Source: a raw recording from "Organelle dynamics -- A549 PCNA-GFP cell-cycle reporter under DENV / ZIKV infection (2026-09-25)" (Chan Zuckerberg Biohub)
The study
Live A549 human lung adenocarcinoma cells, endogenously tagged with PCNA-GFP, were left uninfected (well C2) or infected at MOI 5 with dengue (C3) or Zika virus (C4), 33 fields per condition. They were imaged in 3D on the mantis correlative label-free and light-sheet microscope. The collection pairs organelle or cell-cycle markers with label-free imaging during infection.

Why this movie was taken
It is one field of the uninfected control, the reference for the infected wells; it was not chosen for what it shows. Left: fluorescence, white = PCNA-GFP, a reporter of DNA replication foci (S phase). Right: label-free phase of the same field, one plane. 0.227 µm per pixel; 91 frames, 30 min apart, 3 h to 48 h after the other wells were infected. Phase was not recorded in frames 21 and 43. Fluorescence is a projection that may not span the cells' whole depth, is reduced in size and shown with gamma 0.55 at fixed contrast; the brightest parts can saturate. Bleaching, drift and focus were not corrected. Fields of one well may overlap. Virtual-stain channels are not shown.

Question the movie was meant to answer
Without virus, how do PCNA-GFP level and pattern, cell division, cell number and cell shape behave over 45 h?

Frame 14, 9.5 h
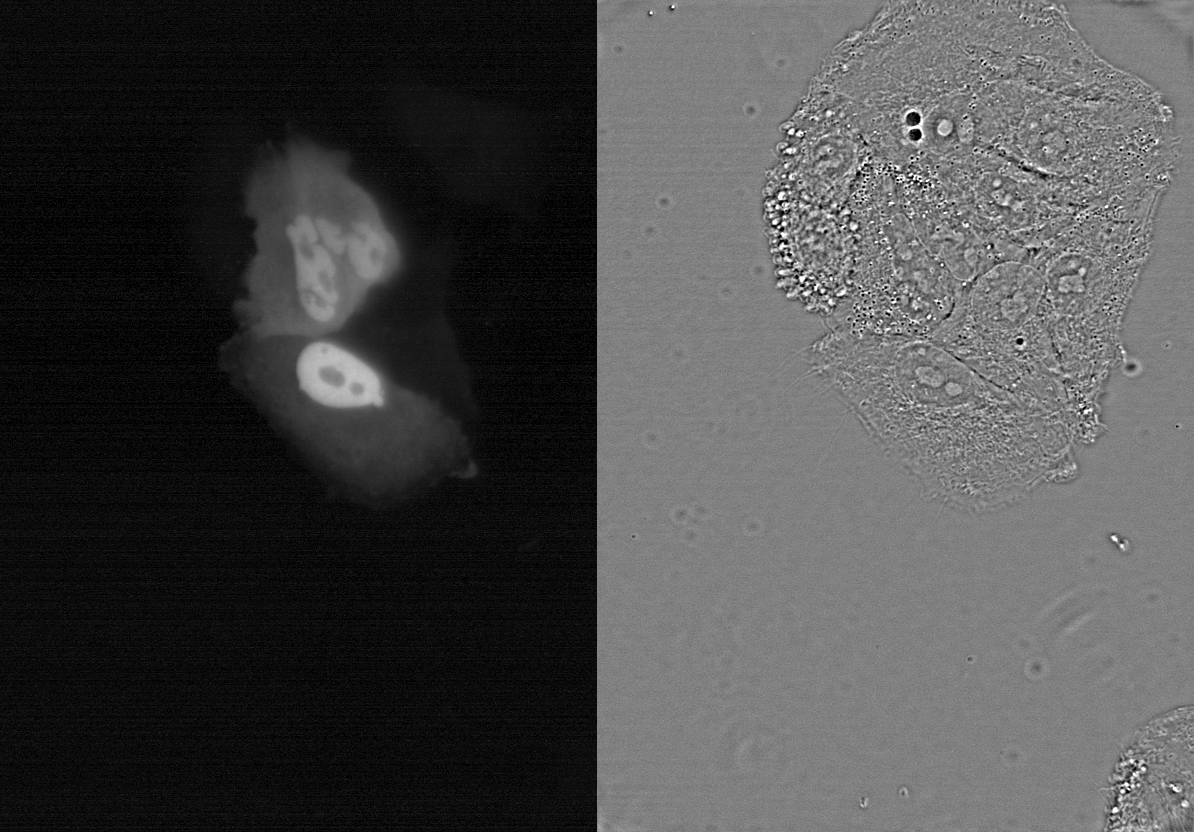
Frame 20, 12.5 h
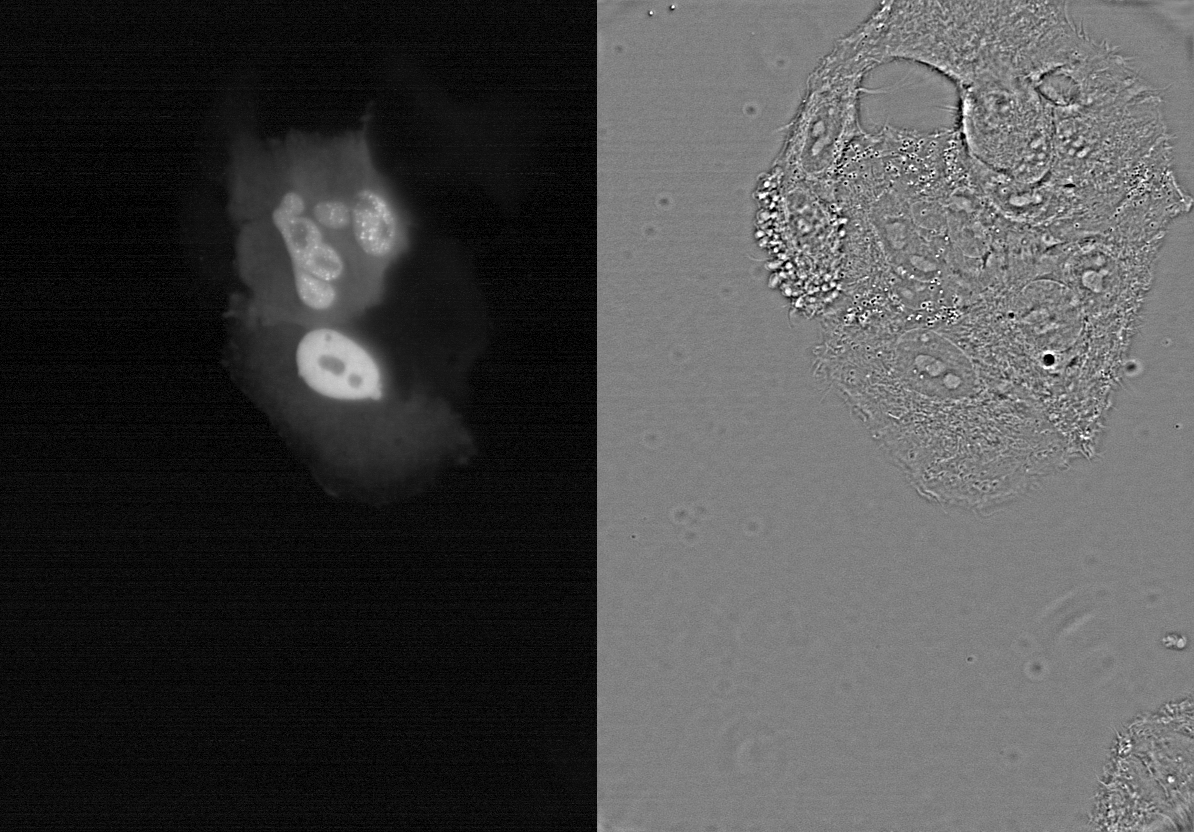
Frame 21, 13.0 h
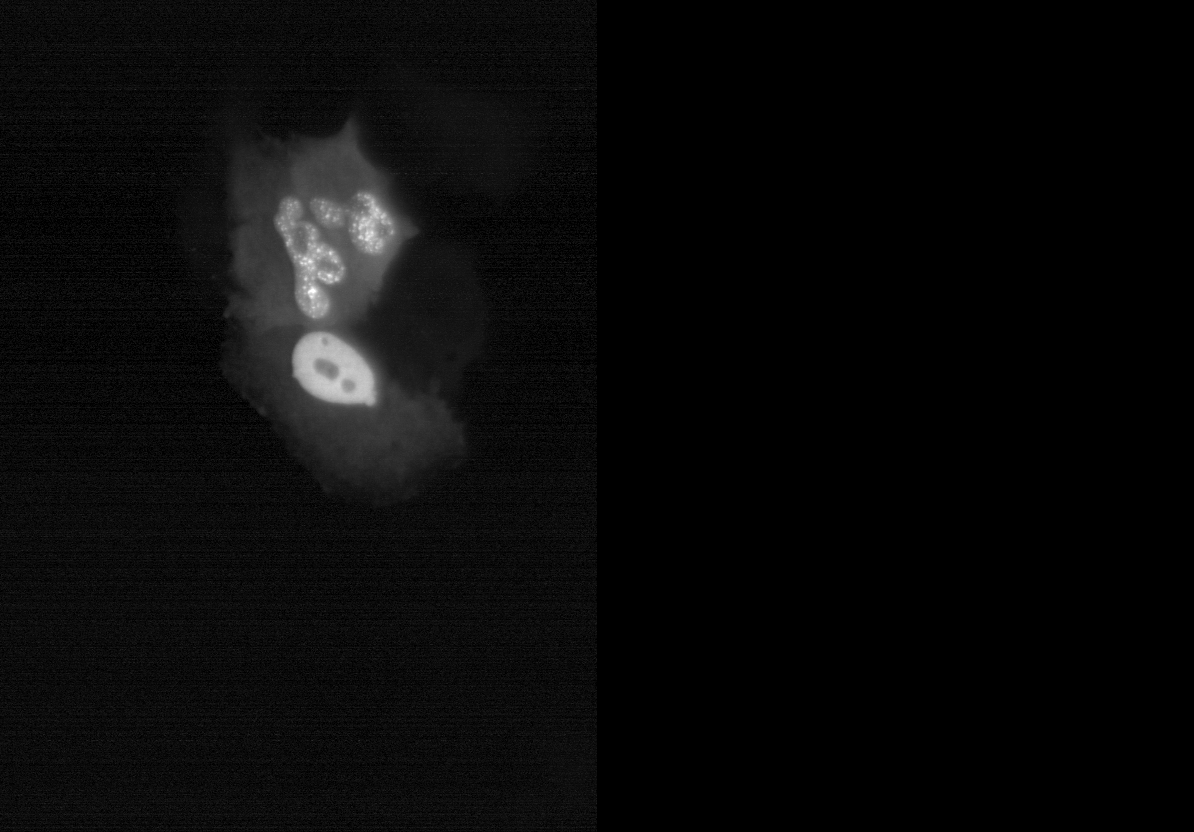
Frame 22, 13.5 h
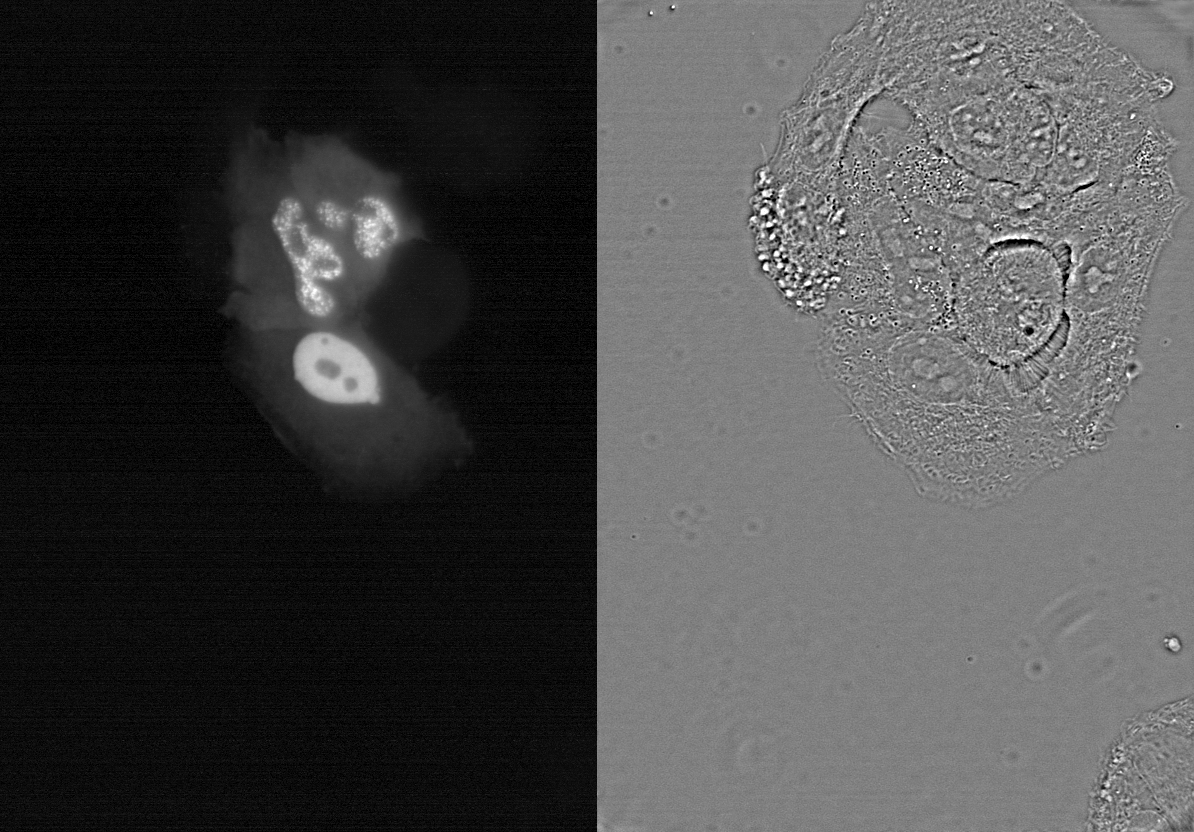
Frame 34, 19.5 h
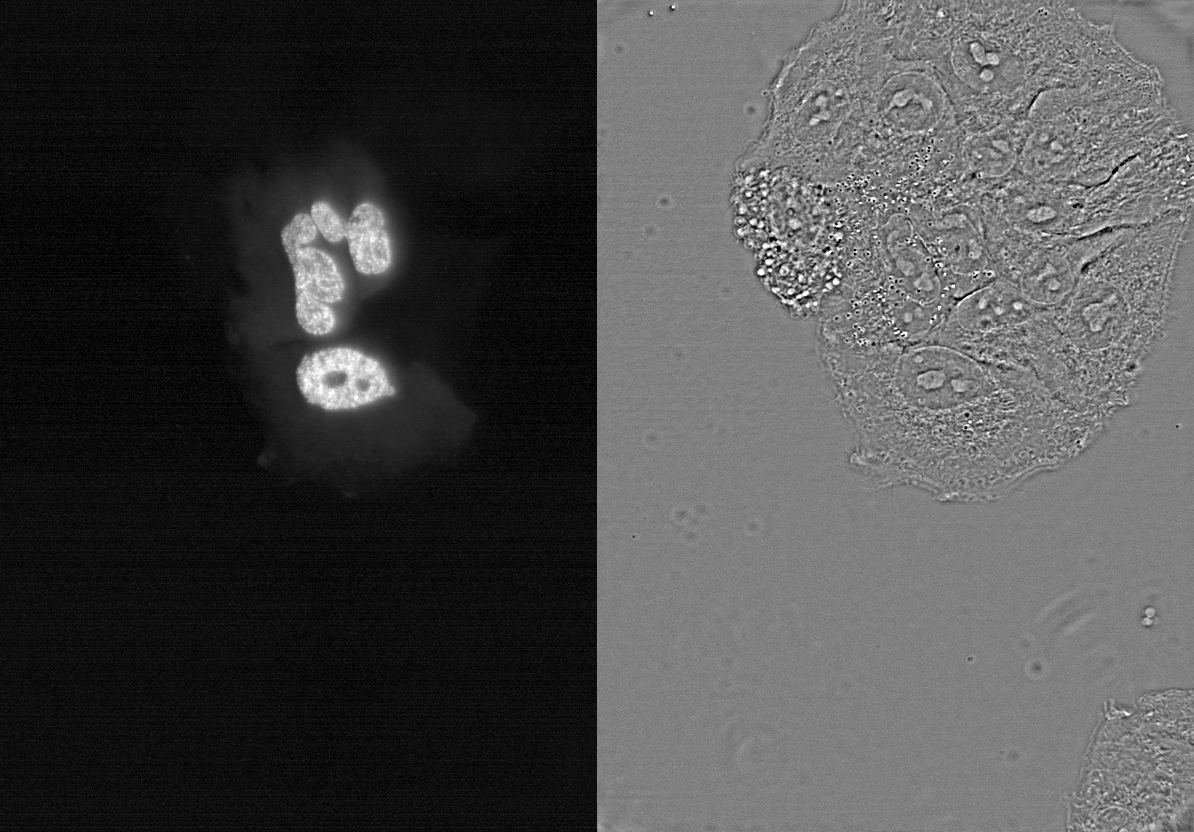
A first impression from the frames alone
Deeply lobed nuclei round up and re-merge during S phase, then lobe again after the next division. Seen: after the founder divides, both daughter nuclei are strongly lobed by 8-12 h, and one has a small body that looks almost separate. During S phase (12.5-24.5 h) the lobes swell, the clefts shrink and the small body gains a broad neck. After the next division the granddaughter nuclei are lobed again; at least the multilobed one fills out from 40 to 46.5 h while replicating. Inference: nuclear import and DNA or protein gain may unfold excess envelope, so lobing would be a reversible, cycle-dependent state rather than permanent fragmentation. All parts of a nucleus gain and lose foci together, so they share replication control. The lower founder's daughters, in the same sheet, are nearly smooth, so lineage matters more than the medium. A heritable lamina or chromosome segregation defect and local squeezing are both open.

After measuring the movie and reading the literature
Some lobed nuclei partly fill out before division
In uninfected lung cancer cells, two of six lobed nuclei followed in film clearly filled out between one division and the next, while others kept their clefts or buds, and part of the apparent re-merging comes from how the replication signal looks.

What the claim needs was not available: 3D volume and surface, a lamin or chromatin marker, and an S-phase block. S phase as the cause is therefore untested.

Of six lobed nuclei followed in uninfected fields, two clearly filled out before the next mitosis, three showed little or no measured gain, and one went the other way.

In this movie the upper founder's two daughters are deeply lobed in G1, and its four granddaughters are lobed to differing degrees. The right daughter is the best case. A small nuclear body hangs on a bridge of 0-2 um at frames 16-30. The neck widens to about 7 um at frame 46, then settles near 5 um at frames 48-52, when the signal is diffuse and foci cannot hide a gap. All three thresholds show the widening. It barely moves in the first five hours of S, solidity is not monotonic, and the contour clips the large lobe in some frames.

The left daughter is the warning. Its clefts seem to vanish at frames 44-45 but are sharp at frame 46, half an hour later, as foci disappear. Its G1 and G2 solidity overlap and its lower neck shows no clear net change. The reverse error also occurs: patchy early-S foci and nucleoli make nuclei look more lobed. Nucleus B in 0105 reads 0.87-0.89, then 0.63-0.73, then about 0.90; 0355 behaves likewise, and even the smooth founder dips in S. Comparing early with late S overstates recovery.

Elsewhere, a dumbbell in 0341 rises from about 0.80 in diffuse G1 to 0.91 in S, with some later frames at 0.83-0.88. Nucleus A in 0105 falls from 0.93-0.95 to 0.90 and keeps a narrow bud into G2. Fields share one well and may overlap. Granddaughters were not segmented; one still has three lobes at the end.

Inferred: nuclei with spare envelope are inflated partway by ordinary interphase growth, in some cells only. Projection could contribute, since tilting lobes can open or close gaps, and it is not excluded even for the right daughter. Time and cell spreading are not separated from growth. Lineage rests on one family; in 0341 a smooth and a lobed nucleus appear to be sisters, which argues against lineage alone, though that link is inferred.

No paper accompanies the data. The nearest work opened, on KIF22 mutants (PMC9302971), reports lobed nuclei after faulty division; excess-lamina geometry is also published (PMC10308086). What remains is one widening neck in an untreated cell: modest, and a new case of a known kind.

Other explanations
1. PCNA-pattern effect: dense foci hide clefts, and nucleolar holes and patchy foci exaggerate early-S lobing. For: left-daughter clefts return f45 to f46; 0105 B reads 0.87-0.89, then 0.63-0.73, then about 0.90; 0355 likewise; even the smooth founder dips. Against: the right daughter's neck stays wide with diffuse signal. About 0.8 that it contributes; it could explain 2 or 3 of the 6 nuclei entirely.
2. Projection, rotation, flattening or focus: a 2D projection can close or open a gap when lobes tilt over each other. For: nuclei turn visibly; depth is unknown. Against: the right daughter changes in one direction over about 8 h (f30-46). Not excluded; about 0.25 for that nucleus.
3. Squeezing or an organelle indenting the nucleus: PCNA-poor zones lie beside concave sides, and the left daughter seems to lobe after mitotic exit. About 0.35 as the cause of lobing.
4. Segregation or spindle error: the giant cell in 0355 divides abnormally, giving bilobed nuclei and a micronucleus. No chromatin marker, so not testable in the main movie. About 0.3 as the cause of lobing.
5. Heritable lamina or lineage trait: founder peanut-shaped in G2, lobing in two generations (n = 1 lineage). Against: in 0341 a smooth nucleus (0.95) lies beside a lobed one (about 0.8); they appear to be sisters, but the division was already under way at frame 1 and the link is inferred. About 0.15.
6. Elapsed time or cell spreading rather than growth: not separable here.

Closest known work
Nearest opened: PMC9302971 (passages): KIF22 mutations give lobed and fragmented nuclei after division in HeLa and RPE-1, scored by solidity; the nuclei keep nuclear proteins. Same: lobing arises through division, same shape measure. Differs: mutants; no recovery through S in the passages read.
PMC4350100 (passages): YB-1 knockdown gives lobulated G1 nuclei, reduced by low nocodazole. Differs: knockdown, no tracking through S in the passages read.
PMC13327547 (passages): progerin cells become lobulated only after mitosis. Differs: progerin.
PMC10308086 (passages): excess lamina area over volume sets nuclear shape. Same: physical principle. Differs: spreading cells at fixed volume.
PMC8481278 (passages): S/G2 nuclei have larger area than G1. Differs: no lobing.
PMC5870926 (passages): KPNA7 depletion gives lobulated nuclei and fewer S-phase cells.
PMC13761373 (abstract only): blebs typically form within 12 h after mitosis and can be long-lived.
PMC2851613 (abstract only): nuclear buds from bridges or in interphase.
Left as possibly new: one thin internuclear-lobe neck widening within one interphase in an untreated cell.

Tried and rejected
Multi-Otsu half-level and local percentile threshold leaked into cytoplasm or merged sisters. The first seeded version gave wrong L/R boundaries at f34-42 and included cytoplasm in G1; replaced by a check, which still clips R's large lobe at f34-48. A check has wrong contours in touching or patchy frames (0341 dumbbell f10, 24-26, 32, 46; smooth neighbour f16-40; 0355 in G1); these were not relied on. My first draft counted 0355 as measured support (0.8 to 0.93); that compared early S with late S, so it is withdrawn. Early G1 (f7-13) and all granddaughters were judged by eye. Not run: 3D analysis, S block, chromatin or lamin imaging (not possible here); infected fields and granddaughter segmentation (not done).

